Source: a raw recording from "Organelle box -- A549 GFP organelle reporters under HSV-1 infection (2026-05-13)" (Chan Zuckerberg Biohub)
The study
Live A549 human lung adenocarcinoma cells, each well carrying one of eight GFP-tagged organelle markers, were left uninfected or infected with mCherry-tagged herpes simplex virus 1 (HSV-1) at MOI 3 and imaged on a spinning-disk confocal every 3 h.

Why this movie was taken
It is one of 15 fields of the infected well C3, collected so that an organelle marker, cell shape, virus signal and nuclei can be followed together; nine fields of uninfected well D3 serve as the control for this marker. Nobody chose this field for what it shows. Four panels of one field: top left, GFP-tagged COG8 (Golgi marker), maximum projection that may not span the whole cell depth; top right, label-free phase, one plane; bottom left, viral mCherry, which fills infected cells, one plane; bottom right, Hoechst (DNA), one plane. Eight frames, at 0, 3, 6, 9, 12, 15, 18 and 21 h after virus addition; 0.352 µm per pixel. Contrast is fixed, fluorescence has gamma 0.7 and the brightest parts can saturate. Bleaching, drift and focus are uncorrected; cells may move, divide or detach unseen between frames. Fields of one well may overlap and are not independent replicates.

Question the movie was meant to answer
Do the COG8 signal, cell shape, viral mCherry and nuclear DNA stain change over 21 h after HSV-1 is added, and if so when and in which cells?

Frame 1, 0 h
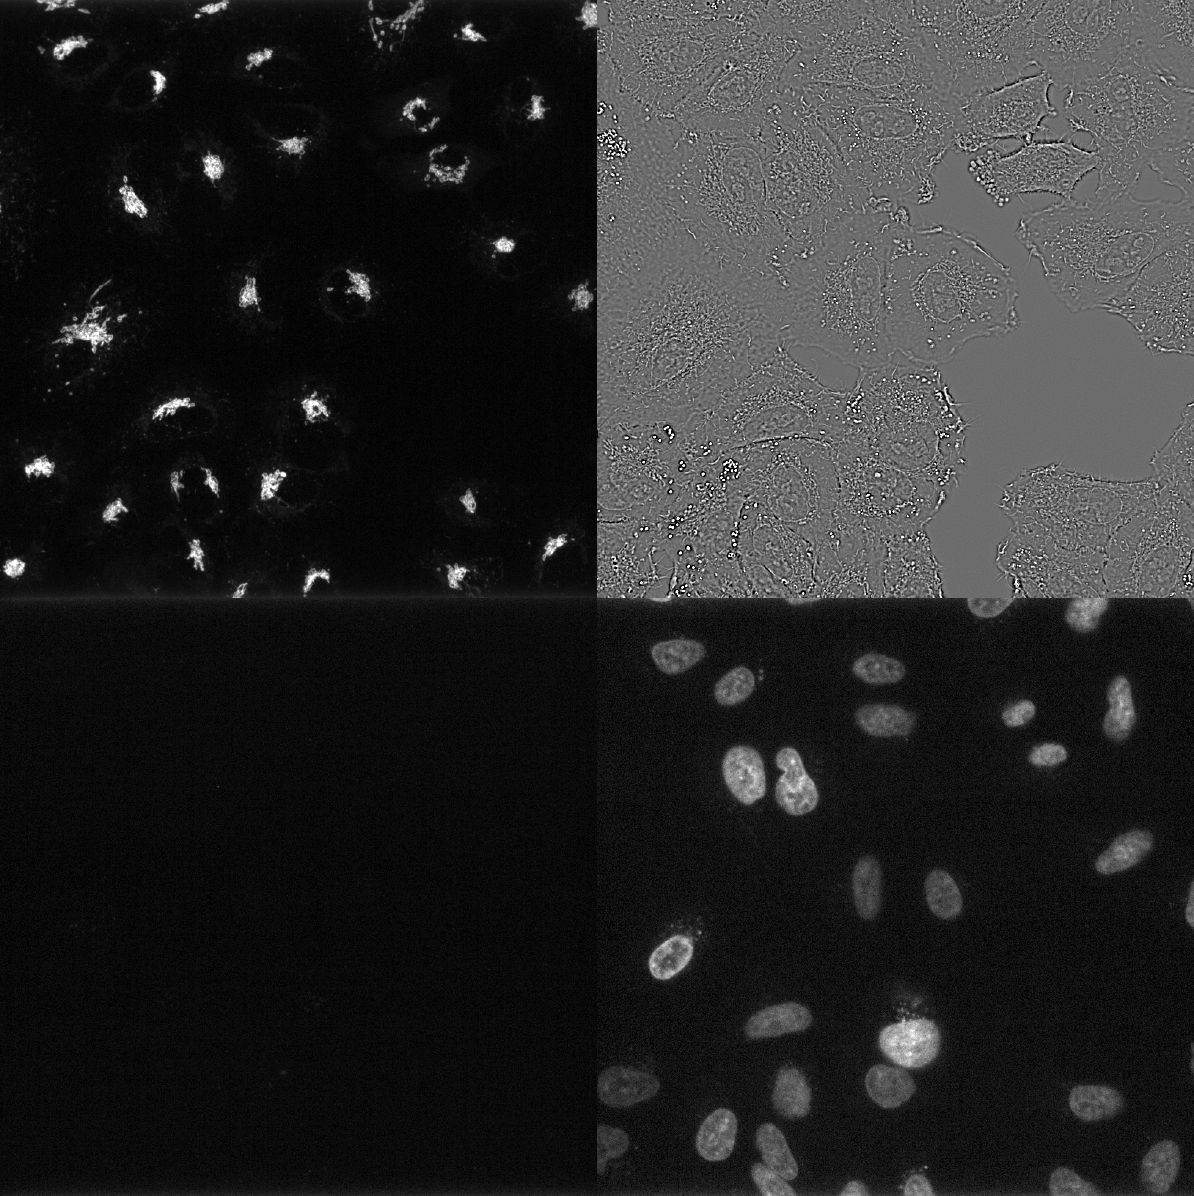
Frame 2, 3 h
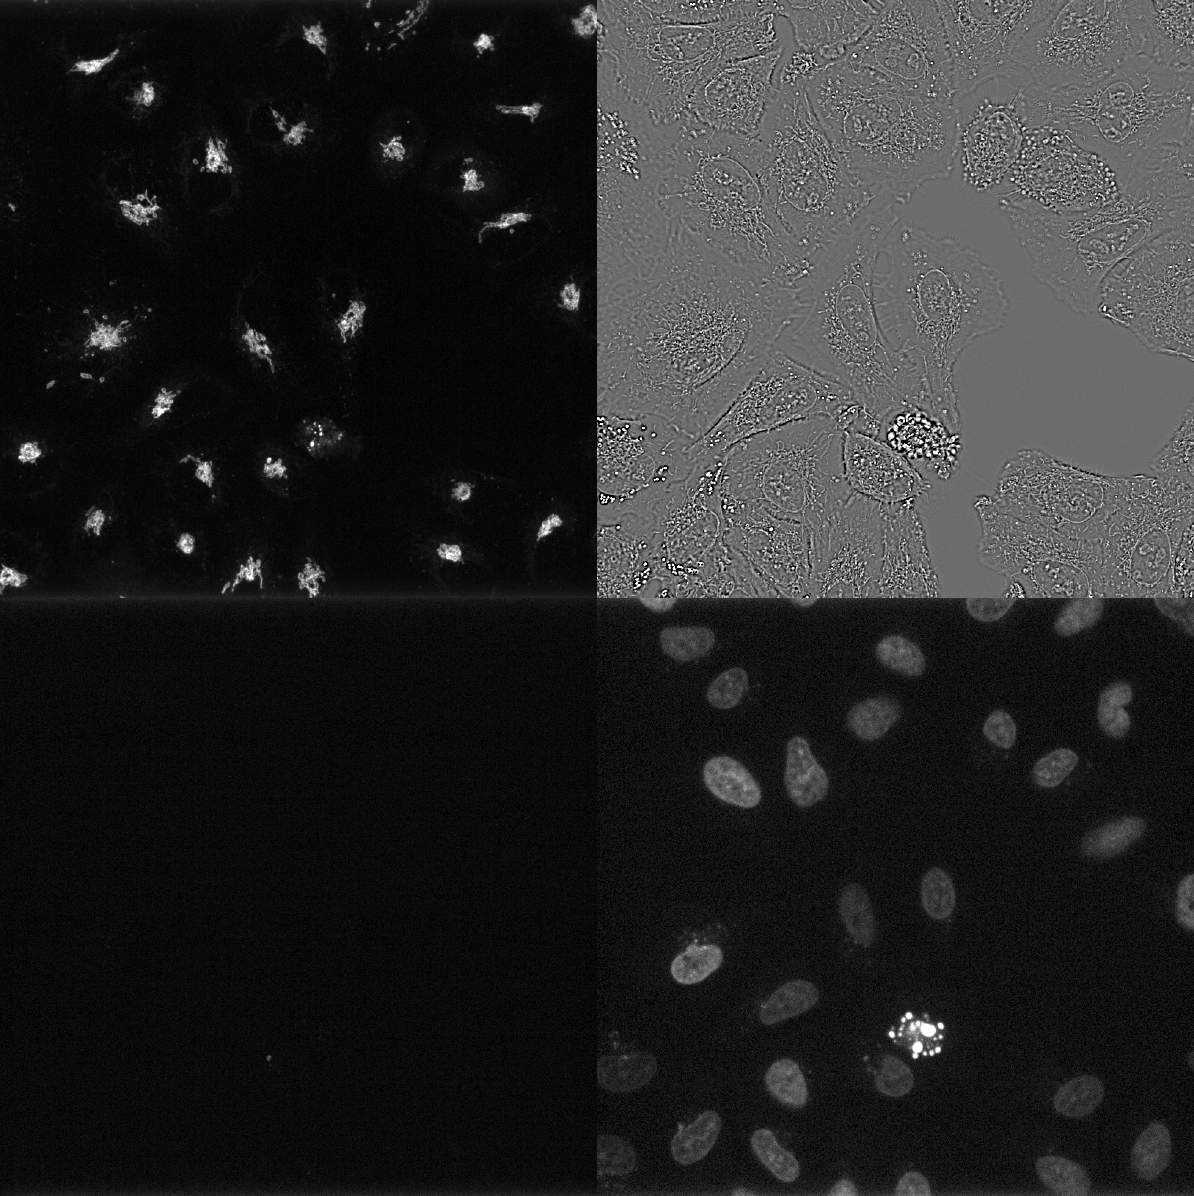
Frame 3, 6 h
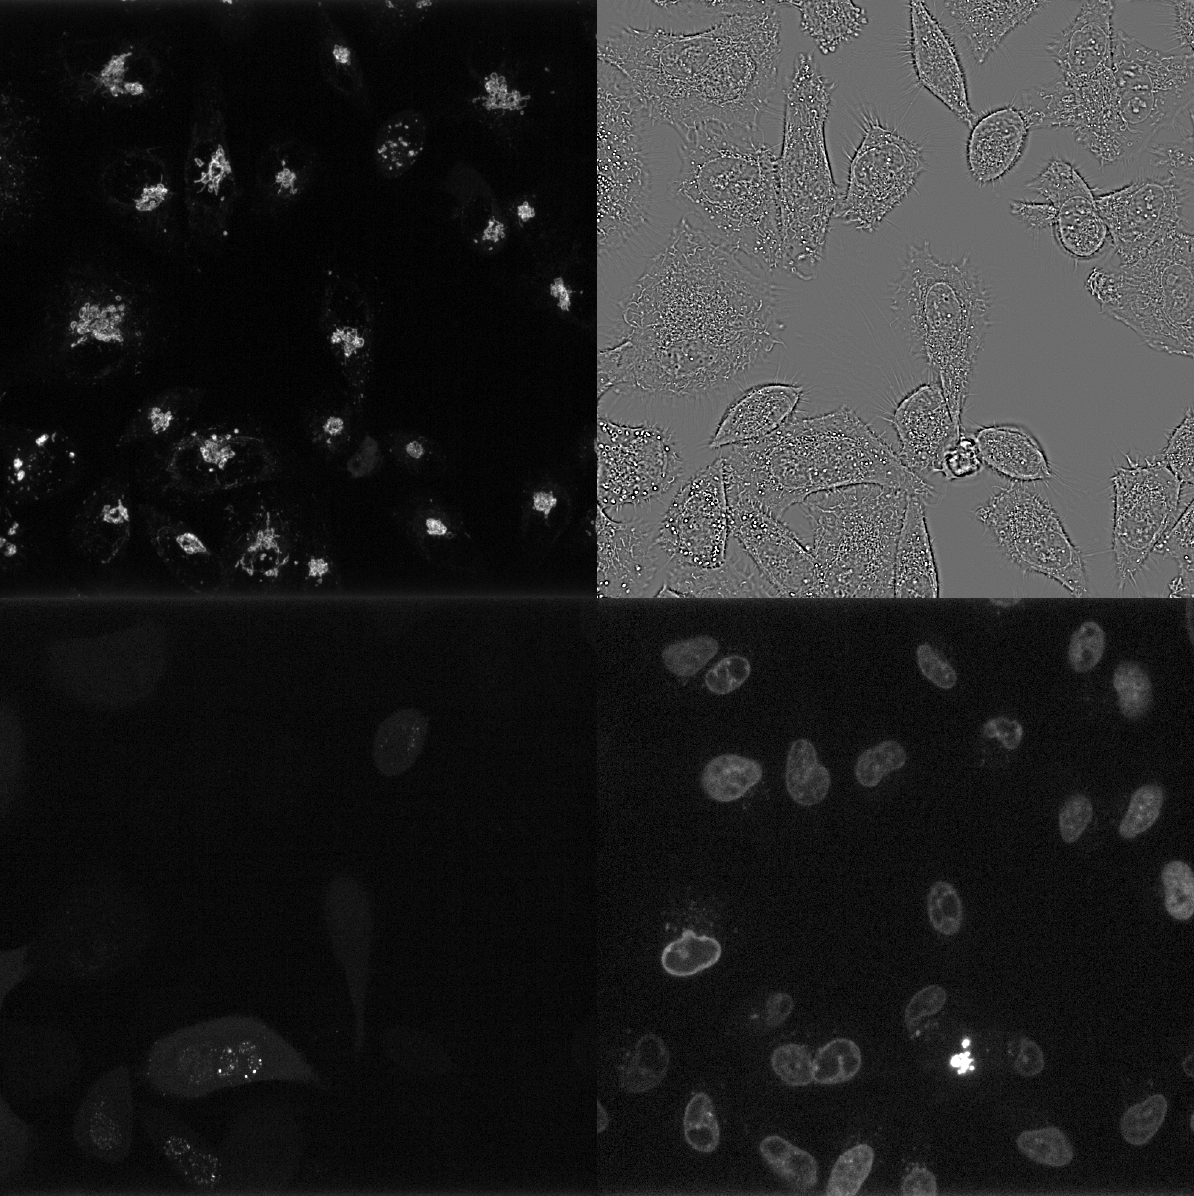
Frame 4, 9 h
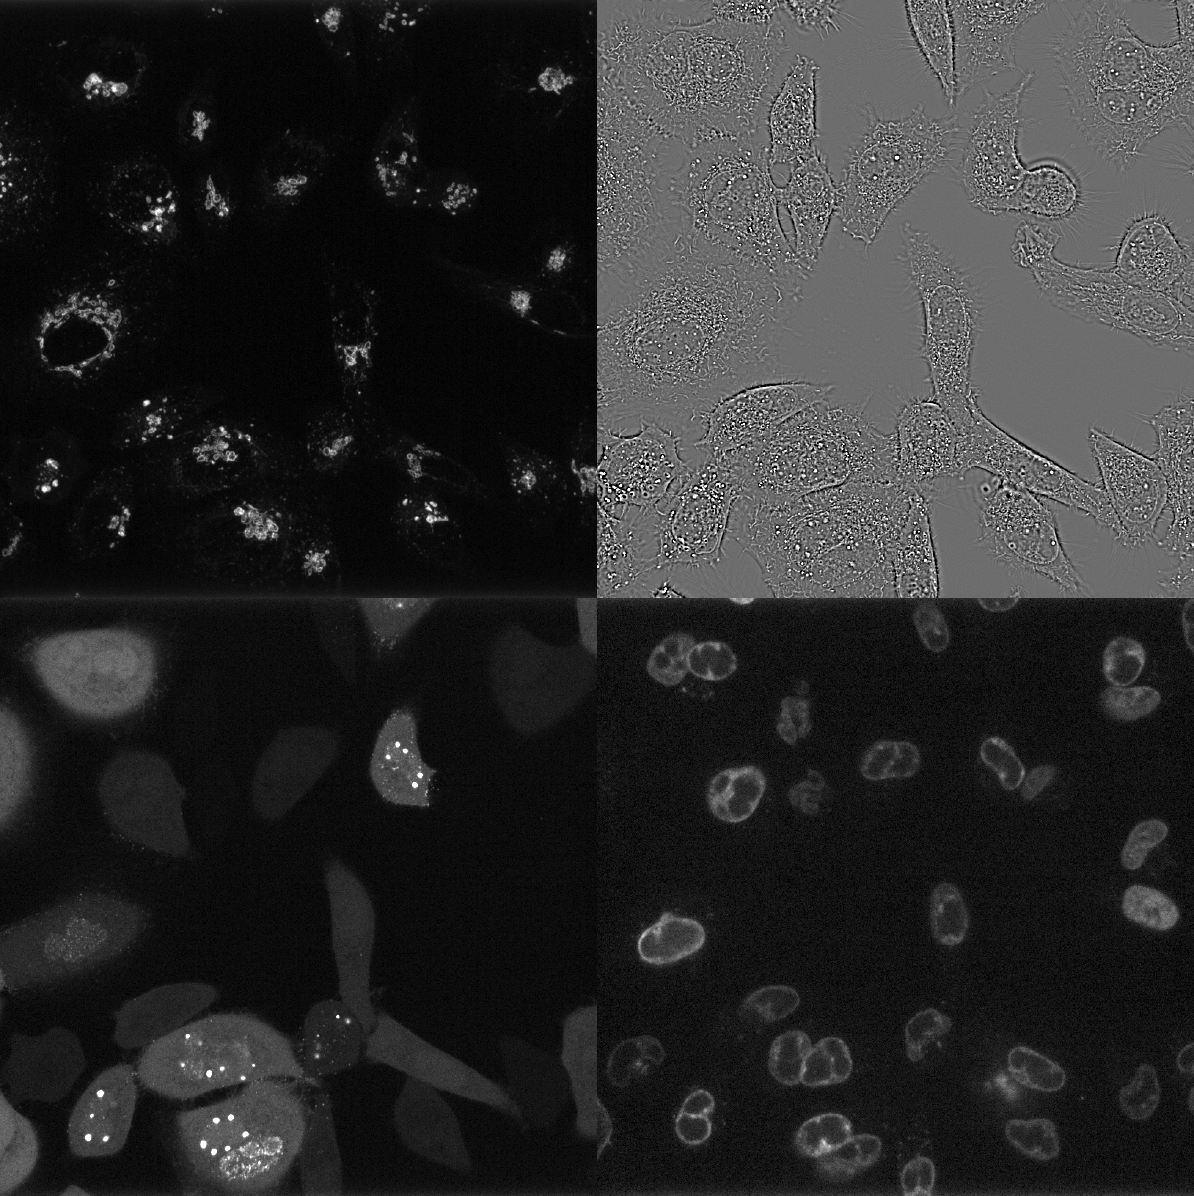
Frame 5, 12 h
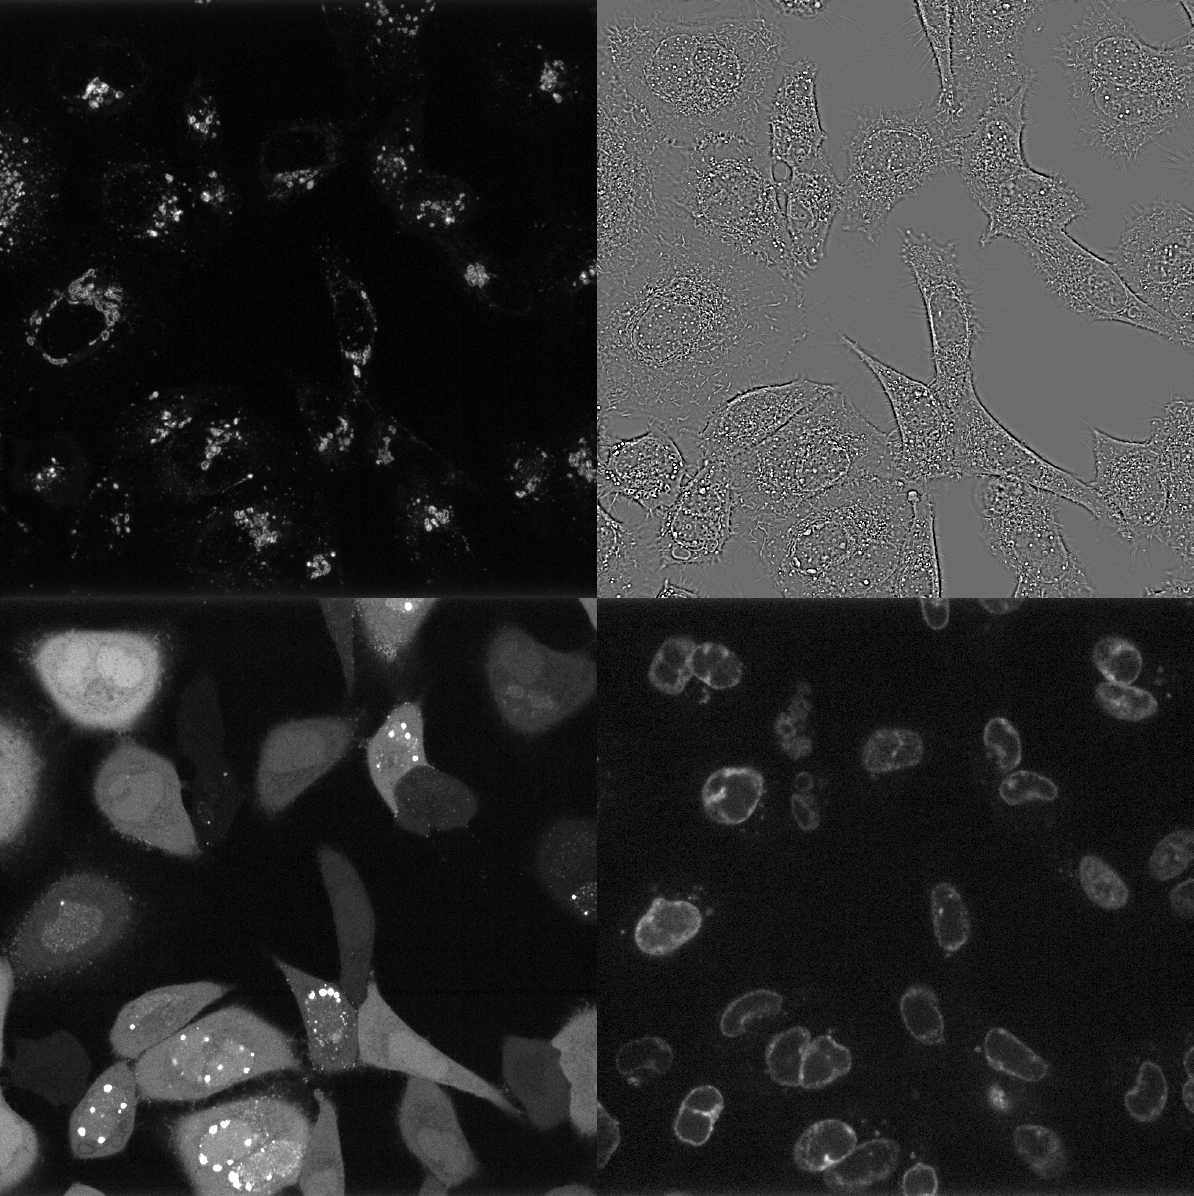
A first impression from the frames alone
Neighbours apparently fuse early, into pairs with abutting nuclei and a pooled Golgi. Seen: separate nuclei at 3 h become touching nuclei in one evenly filled outline by 6 h (three pairs) or 9 h (one lower pair), with COG8 gathered into a shared cluster. Known: HSV glycoproteins can drive fusion, and some strains fuse cells from incoming virions. Inference: fusion this early, sometimes with little mCherry, fits either scarce new glycoprotein or virion-driven fusion. It appears to slow after 9 h although more infected cells express strongly, suggesting a brief competent window or loss of contact area as the sheet retracts.

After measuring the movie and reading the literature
Herpes-infected lung cells fuse within hours
Between about 3 and 9 hours after herpes simplex virus is added, some neighbouring lung cells merge into shared cells with touching nuclei and one pooled Golgi; many neighbours in contact later stay separate, but whether fusion per contact truly slows was not established.

What cannot be settled comes first. No inhibitor, inactivated virus, second colour or membrane dye was used, so the fusogen and its source are untested. The test for a slowdown per contact was run and did not establish one.

What is seen is cell fusion. All four reported pairs in the main field end as one cell; three of the four (A, C, D) are traced from two cells with two Golgis at 3 h, while B's second nucleus cannot be traced uniquely. By 9 h each pair has one main COG8 mass and mCherry ratios of 0.92-0.98 between halves. In C, at 6 h one nucleus has mCherry puncta and its neighbour none, with a dim cleft between; at 9 h there is one cytoplasm. In D the Golgi pools before the nuclei meet. At 21 h nine of ten fused cells score at least 0.89, and 23 of 25 contacts below 0.90.

Fusion repeats in three of three other infected fields. In two uninfected fields I saw no clear merging of spread cells, but one cluster of nuclei pooled two Golgis and controls lack a cytoplasmic marker. All of this is one infected and one control well.

Could the data handling produce it? GFP is a projection, so Golgis of stacked cells could appear joined; mCherry and Hoechst are single planes and agree independently. Saturation and gamma can hide late steps, so late merging may be over- or undercalled. There is no frame averaging, but 3 h gaps leave merges unseen.

On timing, about 12 merges fall in 3-9 h and 1-3 in 9-12 h. Of 36 contacts at 12 h, judged by eye and unblinded, 32 stayed separate to 21 h or until they parted, one edge pair merged by 15 h, one in C3_8 lost its border by 21 h and two are ambiguous. Against a closing window, the fall is significant only for the narrowest early denominator (12 of 32 pairs under 28 µm; p=0.002-0.02), not for 84 or 136 pairs (p=0.22-0.77). A decline remains possible, not shown.

Newly made glycoprotein is favoured over incoming virions because traced pairs are still separate at 3 h. The nearest paper, PMC5962101, reports a 4-8 h window in salubrinal-treated Vero cells at MOI 3. What remains new is an A549 example followed cell by cell, with no drug mentioned in the record. I rate it a new case of a known kind.

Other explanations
1. Virion-driven fusion from without. For: little mCherry in D; a slow Golgi response could hide earlier fusion. Against: A, C, D are separate at 3 h with Golgis 13-20 µm apart; it is described for particular strains at high MOI. About 20-25%; not tested.
2. Pre-existing binucleates or failed division. For: present at 0 h in C3_7 and C3_8, and a clustered group in control D3_2 pools its Golgi. Against: A, C, D are two spread interphase cells at 3 h. Under 5% for these; possible for B and others.
3. Overlap or crowding. For: control nuclei often touch; the GFP is a projection. Against: single-plane mCherry is one plateau. Under 5%.
4. Slowing only reflects fewer early-type contacts, missed late fusions, or denominator choice. For: two late merges, convergence of brightness, p from 0.002 to 0.77 with the definition of contact. Against: 32 of 36 late contacts stay separate. About 55%.

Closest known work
Nearest, PMC5962101 (opened at passages). Same: HSV-1 at MOI 3, fusion rises with MOI, and it is timed: none if salubrinal is removed before 4 h, 50% at 6 h, maximal after 8 h; drug added at 8-10 h gives none, ascribed to rounding cells. Different: Vero cells, drug-induced, endpoint counts; it states fusion rarely occurs in HSV-1 infection.
PMC10892784 (opened at passages): strain ANG gB, syncytia and fusion from without; strain here unknown.
PMC4810564 (opened at passages): superinfection exclusion, not cell fusion.
PMC1779275 and PMC10950026 (abstracts only): fusion from without in CHO cells; nectin-1 loss by gD.
Left as new: an example in A549, with no drug mentioned in the record, followed cell by cell, with Golgi pooling before nuclear contact in one pair (D).

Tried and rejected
Nuclear touching as a fusion measure (control 22-40%, edge artefacts). Valley along the nuclear line (overlaps). Fixed mCherry patches at 21 h (failed its own positive control). mCherry ratio at 6 h. Golgi masses per nucleus (fragmentation dominates). My first claim that no clear fusion follows 12 h is withdrawn, and the stated slowdown per contact is downgraded. D3_4, D3_6, D3_8, D3_0 not opened (limit of five).

